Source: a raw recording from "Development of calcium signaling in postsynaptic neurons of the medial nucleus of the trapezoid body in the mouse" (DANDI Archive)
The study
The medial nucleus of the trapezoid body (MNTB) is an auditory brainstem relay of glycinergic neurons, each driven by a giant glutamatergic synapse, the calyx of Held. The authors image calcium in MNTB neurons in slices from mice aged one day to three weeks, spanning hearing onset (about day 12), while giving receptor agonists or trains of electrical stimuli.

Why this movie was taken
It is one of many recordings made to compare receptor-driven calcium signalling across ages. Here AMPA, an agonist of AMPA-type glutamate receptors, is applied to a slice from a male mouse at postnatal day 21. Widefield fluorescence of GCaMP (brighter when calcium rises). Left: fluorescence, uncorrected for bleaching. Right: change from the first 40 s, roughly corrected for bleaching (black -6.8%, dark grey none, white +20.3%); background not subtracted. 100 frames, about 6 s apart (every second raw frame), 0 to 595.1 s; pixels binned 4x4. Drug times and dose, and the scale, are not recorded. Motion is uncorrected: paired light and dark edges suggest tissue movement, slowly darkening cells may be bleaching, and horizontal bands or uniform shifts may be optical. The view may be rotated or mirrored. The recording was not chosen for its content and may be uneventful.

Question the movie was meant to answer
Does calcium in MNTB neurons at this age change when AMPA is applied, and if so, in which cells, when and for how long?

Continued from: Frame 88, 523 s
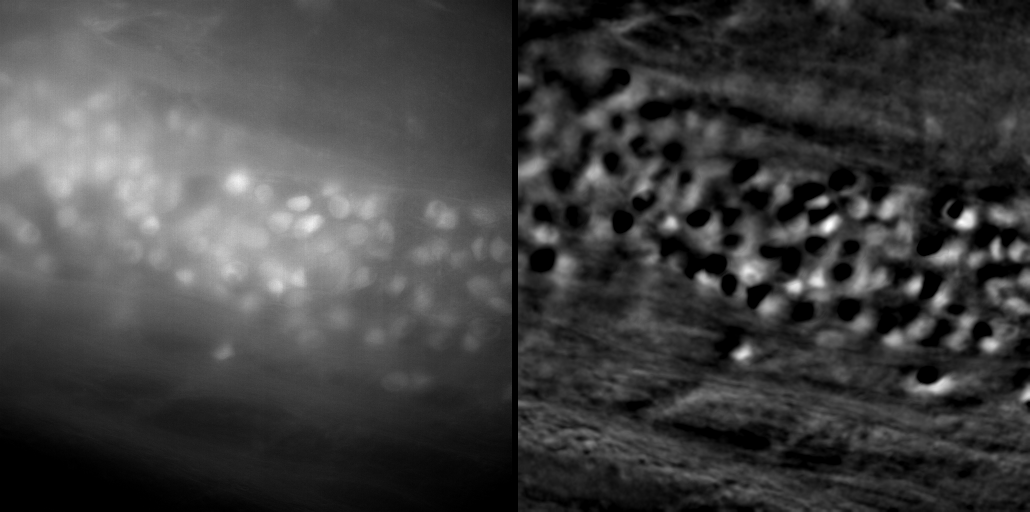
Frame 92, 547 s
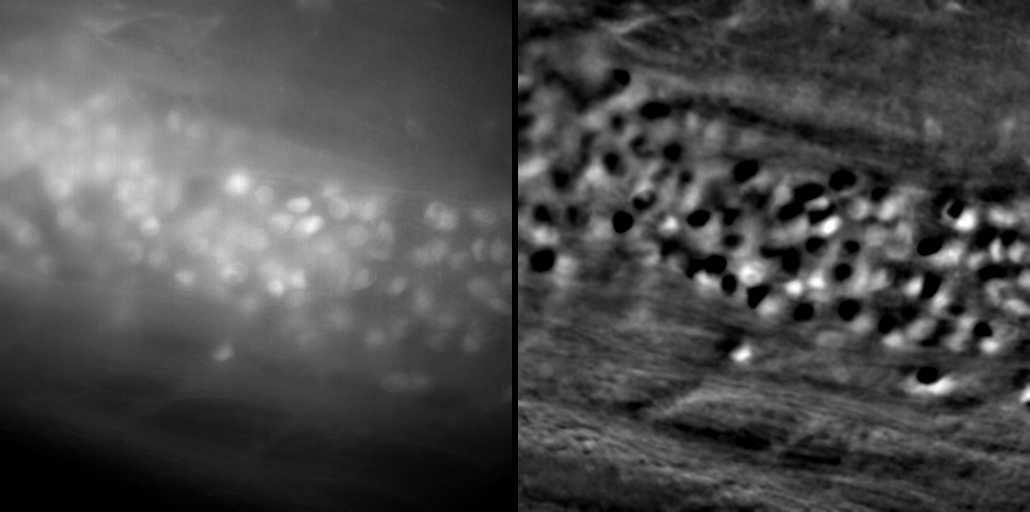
The MNTB neurons show no calcium response between 523 and 547 s. The brighter somata mid-nucleus and at the upper edge hold their level, the isolated cell below the nucleus keeps its fixed dark and bright sides, and no further cell body brightens as a whole.

The fibre tracts and cell-poor tissue lighten by 535 s, dip slightly at 541 s and are lighter again at 547 s. The tissue between somata lightens with them, so the dark areas at the crowded end shrink a little. A shared, wavering recovery fits returning light better than calcium rising at once in axons, glia and neurons. It also makes bleaching, which would not reverse, a weaker explanation for the long darkening noted at 523 s.

With the displacement pattern changing little, a strong second rise across the nucleus should stand out, and none does. A weak response remains possible, especially as the somata are now less sharply focused than during the response at 162-204 s.

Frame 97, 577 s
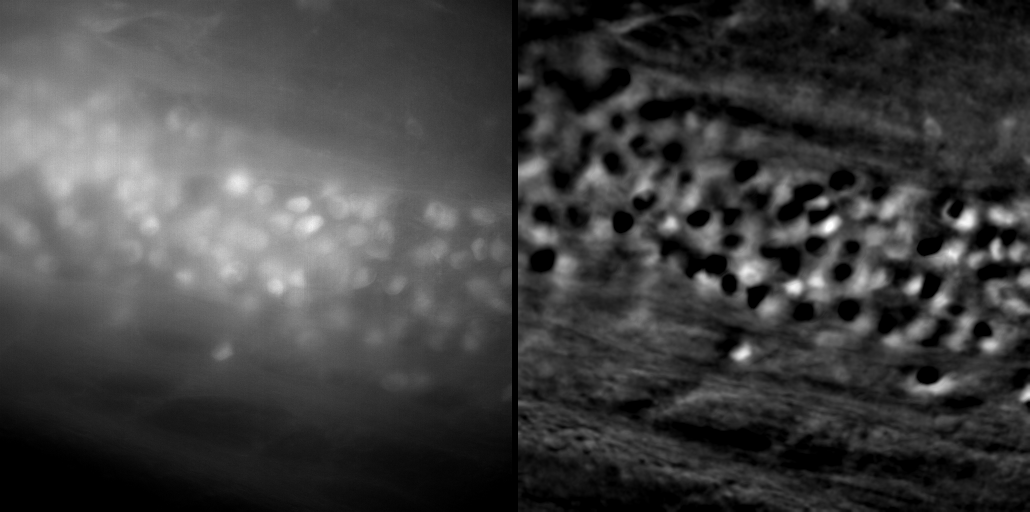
The MNTB neurons show no calcium response between 547 and 577 s. The brighter somata at the upper edge and mid-nucleus hold their level, the paired dark and bright sides elsewhere keep their places, and no further cell body brightens as a whole. The slice is moving little sideways, so a second nucleus-wide rise should be visible, although focus is still slowly softening.

The cell-poor tissue above the nucleus and the fibre tracts below it waver, lighten at 565 s, then darken by 571 s and further by 577 s. The tissue between somata dims slightly with them, so dark patches at the crowded end widen again. This repeats the earlier optical fluctuation and does not indicate calcium falling in axons or glia.

If AMPA were still present this long after the response at 162-204 s, receptor desensitisation, potassium currents or strong buffering could be keeping calcium low, but that is a guess; without a drug schedule, it cannot be told from washout.

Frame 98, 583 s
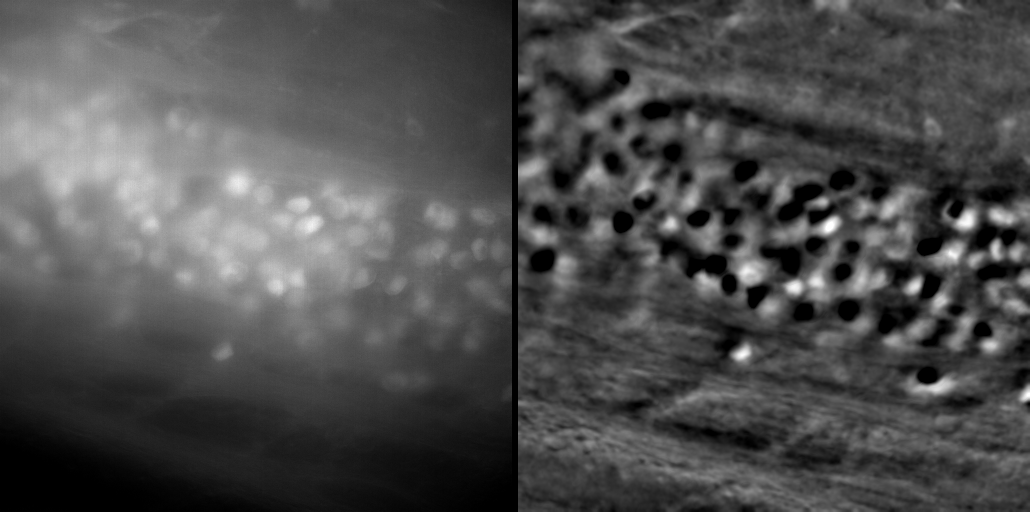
The MNTB neurons show no calcium response between 577 and 583 s. The brighter somata at the upper edge and mid-nucleus hold their level, the dark and bright sides of the other cells, including the isolated ones below the nucleus, keep their shapes and places, and no further cell body brightens as a whole.

The fibre tracts below the nucleus and the cell-poor tissue above it lighten together within one 6 s step, undoing the darkening at 571-577 s. At the crowded end, the dark areas between somata shrink back to compact patches. The response at 162-180 s was far stronger above the nucleus than below it, followed the tissue border and picked out cell bodies; this brightening is similar on both sides and picks out none. Returning light is therefore the likelier cause, and this is not a late AMPA response. A weak response in individual displaced somata still cannot be excluded.

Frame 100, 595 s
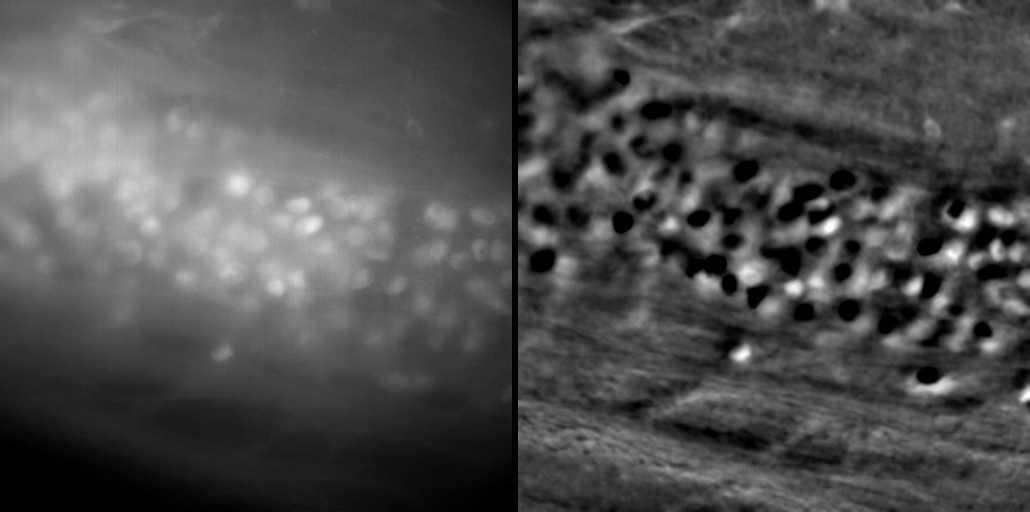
The MNTB neurons end the recording with no second calcium response. Between 583 and 595 s the somata, including the isolated cell below the nucleus, keep the same dark and bright sides, and the fibre tracts change by no more than their usual flicker.

Across the whole movie there is one widely shared calcium rise, probably the response to AMPA. It begins at about 162 s in the tissue above the nucleus, reaches the somata by 168 s, peaks at 174-180 s and is over in the nucleus by about 210-216 s. The nucleus rises by only about 3%, with a few somata standing out, against about 8% in the tissue above. The somata that brightened later did so slowly and at different times, alongside shifts in position and focus, so they are weak candidates.

The small nuclear signal does not show that P21 neurons respond weakly. Out-of-focus light dilutes somatic changes, transients shorter than the 6 s sampling could be missed, and delivery time and dose are not recorded. Vehicle controls and an AMPA-receptor blocker would be needed to prove the cause.

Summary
MNTB principal neurons receive glutamate from a calyx of Held and release glycine onto auditory targets. Bath AMPA bypasses calyceal release, and calcium could enter through calcium-permeable AMPA receptors or depolarisation-opened channels, against buffering and extrusion. Desensitisation and potassium currents would limit this drive.

At 0 s the somata show only baseline fluorescence. The slice shifts from 18-24 s and again at 60 s, giving cells paired dark and bright sides, but is almost still by 108-156 s. At 162 s the tissue above the nucleus starts to brighten, and by 168 s all measurable somata rise too. The tissue above gains about 8% and the nucleus about 3%, peaking by 174-180 s; the nucleus is back near its earlier level by 210-216 s. From about 216 s individual somata brighten slowly at different times while neighbours darken or blur, and sharpness shifts from the crowded to the sparse end, so depth was probably drifting. Straight dark bands come and go throughout the movie and are probably optical. No second abrupt, shared rise appears by 595 s.

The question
Yes, calcium probably changes once: compare 156, 168, 180 and 210 s. The rise starts at 162-168 s and stays above half its peak in the nucleus for about 30 s. It includes the measured somata together, although most brighten no more than the tissue around them; a few exceed it, at the upper edge of the crowded part, the lower edge mid-nucleus and in the sparser part. The strongest signal lies outside the nucleus. Stillness of the slice, the tissue-shaped pattern and the picked-out cells argue against movement and light fluctuation. Four other AMPA recordings of this study, including two at P21, begin to rise at about 144-162 s, weakly in one, which supports agonist delivery around then. This remains an inference, because drug time and dose are not recorded. True somatic amplitude is uncertain, since out-of-focus light dilutes it and scattered light from brighter tissue may add to it. Slow brightening after 216 s, including a diffuse 1-3% in the nucleus at 367-421 s, cannot be separated from drift.

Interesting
1. The tissue outside the nucleus responds first and more strongly than the MNTB (high confidence in the difference in fractional signal, low in its cause). It may hold more responsive neurons, neuropil or glia, receive the drug earlier, or have less bright background to dilute the change. In hippocampus, NG2 glia have calcium-permeable AMPA receptors (PMC3063786). Cell-type-restricted GCaMP with spike block and an AMPA-receptor blocker would test this.

2. Only a few MNTB somata stand out from the shared rise, and at 0 s some somata have a bright rim and dim centre while others look filled. Responders could differ in receptors, buffering, indicator expression or health, or simply lie in focus (moderate confidence in the difference, low in its cause). Confocal imaging with a viability dye, then a depolarising challenge, would separate these.

3. Depth keeps changing after the response, with different somata sharp at 325 and 523 s. AMPA-driven ion and water entry might swell the tissue, but the slice was already moving before 162 s, so mechanical or perfusion drift is likelier (low confidence in swelling). Repeated z-stacks with vehicle, AMPA and a blocker would test this.

